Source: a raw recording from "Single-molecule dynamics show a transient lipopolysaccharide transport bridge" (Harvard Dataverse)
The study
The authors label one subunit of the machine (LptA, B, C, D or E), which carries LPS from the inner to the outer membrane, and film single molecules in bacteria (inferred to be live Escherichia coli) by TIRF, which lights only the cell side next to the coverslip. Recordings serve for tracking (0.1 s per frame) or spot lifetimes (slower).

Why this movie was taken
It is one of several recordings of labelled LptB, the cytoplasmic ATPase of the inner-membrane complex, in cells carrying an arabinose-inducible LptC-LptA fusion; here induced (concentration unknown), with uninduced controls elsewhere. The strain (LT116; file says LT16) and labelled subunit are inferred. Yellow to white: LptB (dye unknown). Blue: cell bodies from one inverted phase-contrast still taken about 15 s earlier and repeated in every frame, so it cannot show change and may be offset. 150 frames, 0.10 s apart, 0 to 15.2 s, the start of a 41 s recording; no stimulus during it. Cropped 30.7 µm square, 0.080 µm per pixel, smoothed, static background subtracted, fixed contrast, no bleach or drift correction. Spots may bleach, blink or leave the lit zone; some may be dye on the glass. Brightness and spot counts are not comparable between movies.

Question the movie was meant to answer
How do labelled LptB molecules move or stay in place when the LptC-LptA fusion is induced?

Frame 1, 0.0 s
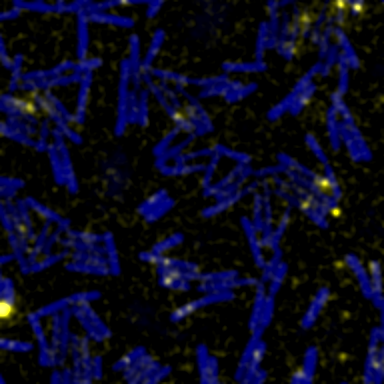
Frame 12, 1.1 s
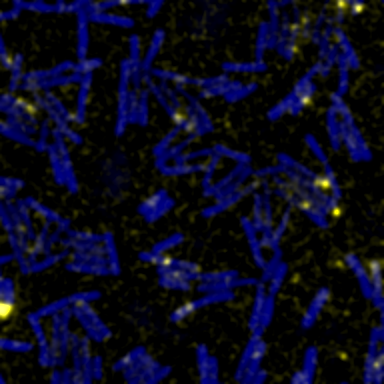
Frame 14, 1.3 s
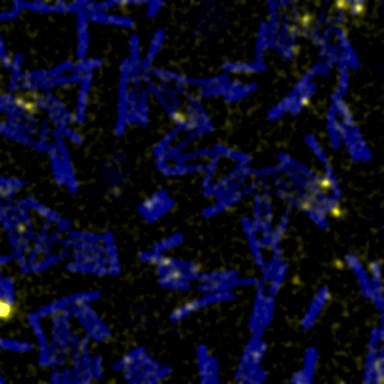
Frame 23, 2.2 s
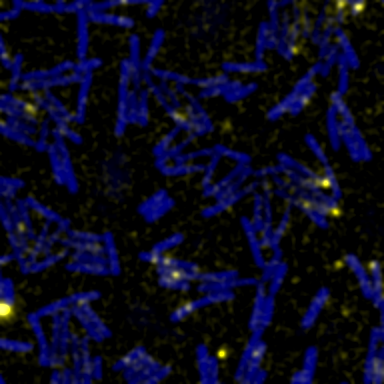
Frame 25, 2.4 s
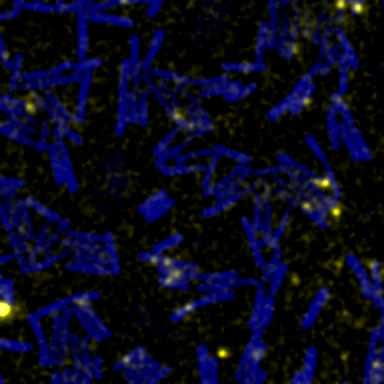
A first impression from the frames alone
One LptB site in a single rod is lit more often and more brightly late in the recording, while many early sites are lost. The notes do not describe this site. The sampled frames show LptB signal there at 0.0 s and again near 5.4 s, a bright flash at 8.7 s, a return at 10.4 s, and near-continuous light from about 11.6 s. By 14.3 to 15.2 s it is among the brightest spots in the field, always at roughly the same place in the rod. Bleaching alone would make a site fade, so something relights or adds label here. Inference: several mobile complexes may dock in turn at one persistent outer-membrane partner, or a small Lpt assembly may be growing. One blinking molecule moving closer to the glass, an aggregate, or late-arriving dye could look the same.

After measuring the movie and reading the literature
A late-brightening spot that wanders, not one site
At the tip of one bacterium, a spot of the LPS-export protein LptB does get brighter late in the film, but it wanders by up to about 0.6 micrometres rather than staying at one site, and late-brightening spots turn up in all six movies, including both uninduced controls, so nothing special to this site is shown.

What cannot be tested comes first. Raw unclipped intensities, the remaining 26 s, fixed cells and an LptD image are not available, so the number of molecules and any docking partner are untested. The test for two simultaneous emitters was run and was not decisive.

LptB is the cytoplasmic motor of the inner-membrane half of the LPS export machine. The first reader saw one spot brighten while others faded, always in one place, and suggested successive docking at a fixed outer-membrane partner or a growing assembly.

The brightening is real in this one site: 28, 66 and 107 units over successive thirds, with an early flash, dim and dark intervals, and almost continuous light after about 11.4 s. The display clips in 18 frames, so the late level is a lower bound.

The fixed place is not real. The spot lies at a rod tip, slides about 0.6 um at 11.5-12.4 s and returns by 14 s. Its mean squared displacement rises from 0.023 to about 0.1 um2, whereas 4 of 4 measurable immobile spots, followed with the same tracker, stay below 0.01. A looser tracker had jumped to neighbours at several references. A stationary dye or a stationary docking site fits poorly; a moving partner is not excluded.

Two spots are suggested, not shown. Frames 133-137 look double, and frame 136 fits two spots clearly better than one elongated spot. But strict two-spot frames are 7 of 99 here, 5 of 141 and 13 of 128 at references, and 8 of 120 in simulations of a strongly blurred single molecule.

The pattern is not special. Late-brightening sites occur in 6 of 6 movies, including 2 of 2 uninduced controls, and in the induced movies rises are about as frequent as falls. Of the 17 other late risers, 8 show a clearly growing displacement and 9 do not; two lie off the cells, so late light alone does not even prove LptB in a cell.

The best reading is ordinary: mobile, confined LptB near a cell end, probably a few molecules exchanging but possibly one that wanders and blinks. Confined wandering on this scale is known for TonB, within a 0.27-um radius. The record names transient LPS bridges as the study's subject; the paper could not be opened. What remains is a correction: a spot that looks fixed in sampled stills is moving.

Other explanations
1) One wandering, blinking molecule or complex: about 25 per cent. For: one spot in most frames; two-spot rate not above references. Against: frame 136.
2) Successive docking at one fixed outer-membrane partner: about 5 per cent. For: repeated lighting. Against: different positions between episodes and sliding within one. A mobile partner is not excluded; no LptD image exists to test it.
3) Growing Lpt assembly: about 5 per cent. For: highest level late. Against: nearly dark at 9.5-10.3 s. Raw stoichiometry cannot be tested.
4) Dye on glass: about 3 per cent here. For: 2 of 13 late risers with phase data lie off cells. Against: this one moves.
5) Focus or drift: about 2 per cent. For: focus was not measured directly. Against: immobile spots stay put; field dims overall.

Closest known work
Nearest opened: PMC5147803 (passages read). Single-molecule tracking in live E. coli shows inner-membrane TonB confined to a 0.27-um radius and outer-membrane FepA to 0.18 um. Same: confined wandering on a similar scale. Differs: other proteins; no late-brightening site. What is left as new: nothing beyond one more example, with LptB.
PMC10842706 (source; tried, not openable): same data by record.
Search openings only: PMC5957405 (polar Tsr recovers after bleaching; slower, stable clusters); PMC3774629 (non-specific dye gives immobile false spots); PMC8727689 (Lpt complex stability, no single-molecule site dynamics as far as the opening shows).

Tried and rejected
Two-spot counting: in the looser version reference B fires in 37 frames, G in 24 and C in 15 against 15 here; strict version also not distinctive. My earlier statement that two spots were shown is withdrawn to 'suggestive'. Intensity levels: BIC weakly prefers two; steps at other sites vary from 54 to 141, so no single-molecule unit. Rank: largest absolute rise in main but 8th of 59 by ratio. The first draft miscounted the other induced movies; there are three. MSDs at some other late risers, notably in other2, start high (0.12-0.17 um2), probably jumping between neighbours, and cannot be read as motion (inference). Two early scripts failed on the greyscale control; rerun in a check.

Could processing have made the result? Smoothing merges close spots, the fixed contrast clips bright levels, and 2D projection of a curved tip shortens real displacements; none moves one spot while immobile ones stay. The crop edge hides the rest of the cell, and the 15-s excerpt of a 41-s recording makes 'late' arbitrary. The first reader's sampled stills probably hid the motion.

